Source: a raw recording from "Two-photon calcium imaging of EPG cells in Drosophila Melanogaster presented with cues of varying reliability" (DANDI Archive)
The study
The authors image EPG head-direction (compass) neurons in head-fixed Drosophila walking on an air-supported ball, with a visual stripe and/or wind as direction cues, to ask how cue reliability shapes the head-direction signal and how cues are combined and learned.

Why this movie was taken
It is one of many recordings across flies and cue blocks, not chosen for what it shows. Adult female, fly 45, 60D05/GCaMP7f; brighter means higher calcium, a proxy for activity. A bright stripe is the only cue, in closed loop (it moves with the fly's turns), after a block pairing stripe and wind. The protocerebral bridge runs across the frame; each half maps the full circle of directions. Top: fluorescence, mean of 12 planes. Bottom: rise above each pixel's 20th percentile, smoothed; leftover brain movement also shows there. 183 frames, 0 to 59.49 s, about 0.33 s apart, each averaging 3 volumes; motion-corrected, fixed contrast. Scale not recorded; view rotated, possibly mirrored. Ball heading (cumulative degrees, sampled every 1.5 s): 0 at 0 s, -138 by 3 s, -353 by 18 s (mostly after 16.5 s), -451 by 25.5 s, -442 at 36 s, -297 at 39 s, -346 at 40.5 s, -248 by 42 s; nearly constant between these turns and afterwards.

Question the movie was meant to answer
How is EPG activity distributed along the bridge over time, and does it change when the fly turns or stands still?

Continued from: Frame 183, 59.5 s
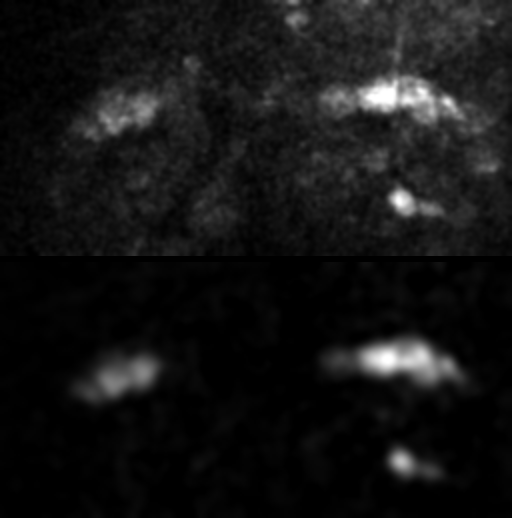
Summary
EPG neurons hold one compass bump, copied in each half of the bridge. It starts in outer glomeruli of the brighter half, moves to the ring's seam by 2.9 s as the fly turns, and creeps onward by about 25 to 30 degrees, mostly by 8.5 s. It rotates in the same direction at 16.3 to 18.0 s and 22.9 to 26 s, steps once more that way at 35.6 s, swings back with reversals between 36 and 42 s, then settles and holds to 59.5 s.

Falling heading moves the bump one way along the bridge and rising heading the other. With eight glomeruli taken as 360 degrees, bump position follows the sampled heading almost one for one (slope 1.0, r = 0.99 over 40 samples), including the 200-degree turn near 17 s. P-EN drive probably rotates the bump. Recurrent excitation, stripe input or both hold it; this movie cannot separate them.

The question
Yes for position. EPG activity is localized in each half, wrapping across the seam at some headings, and moves along the bridge during turns (2.0, 17.3, 25.2, 36.6, 41.8 s). It persists when heading is nearly constant (27.8 to 35.3 s, 47.7 to 59.5 s), apart from creeps of less than one glomerulus. Similar headings recruit similar but not identical glomeruli: the bump returns close to its starting place at about 41 s, but sits roughly 40 degrees short of it at 18 to 22.9 s, and the two seam holds differ by less than their headings do. Activity is often stronger during turns and dims afterwards. Heading every 1.5 s misses short turns, and constant heading does not prove standing still, since the fly could walk straight.

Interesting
1. Bump strength varies at a fixed position: activity falls by at least a third between 18.0 and 22.2 s while the bump's centre hardly moves, so expression alone cannot explain it. Turn-related drive or arousal could; other work reports EPG bump intensity rising with turning speed (PMC5440168). Fairly sure of the difference, unsure of the cause. Test: regress amplitude on turning and forward speed at each bump position, with P-EN silencing.

2. The same half holds the brighter peak in every frame, whether its bump moves outward (17.3 s) or inward (36.6 s), and in this fly's wind-only recording too. This favours expression, tilt or depth over turn-side drive; fairly sure. Test: co-express a calcium-insensitive fluorophore and compare left and right turns.

3. Between 18 and 22.9 s the bump holds about 40 degrees off its starting alignment with heading, then closes the gap in about a second as it starts moving again, more than the sampled heading changes. Stripe input may correct the ring best when it is already moving; low confidence, since a turn between samples could mimic this. Test: align the bump to full-rate heading, with and without the stripe.

4. The tailed spot is dim at 17.3 s but bright at 59.5 s with a similar bridge pattern, and it keeps brightening for several seconds after the bump stops at 18 s. Slow soma calcium, two overlapping cells or a depth shift could explain this; low confidence. Test: inspect single planes, then label single cells.

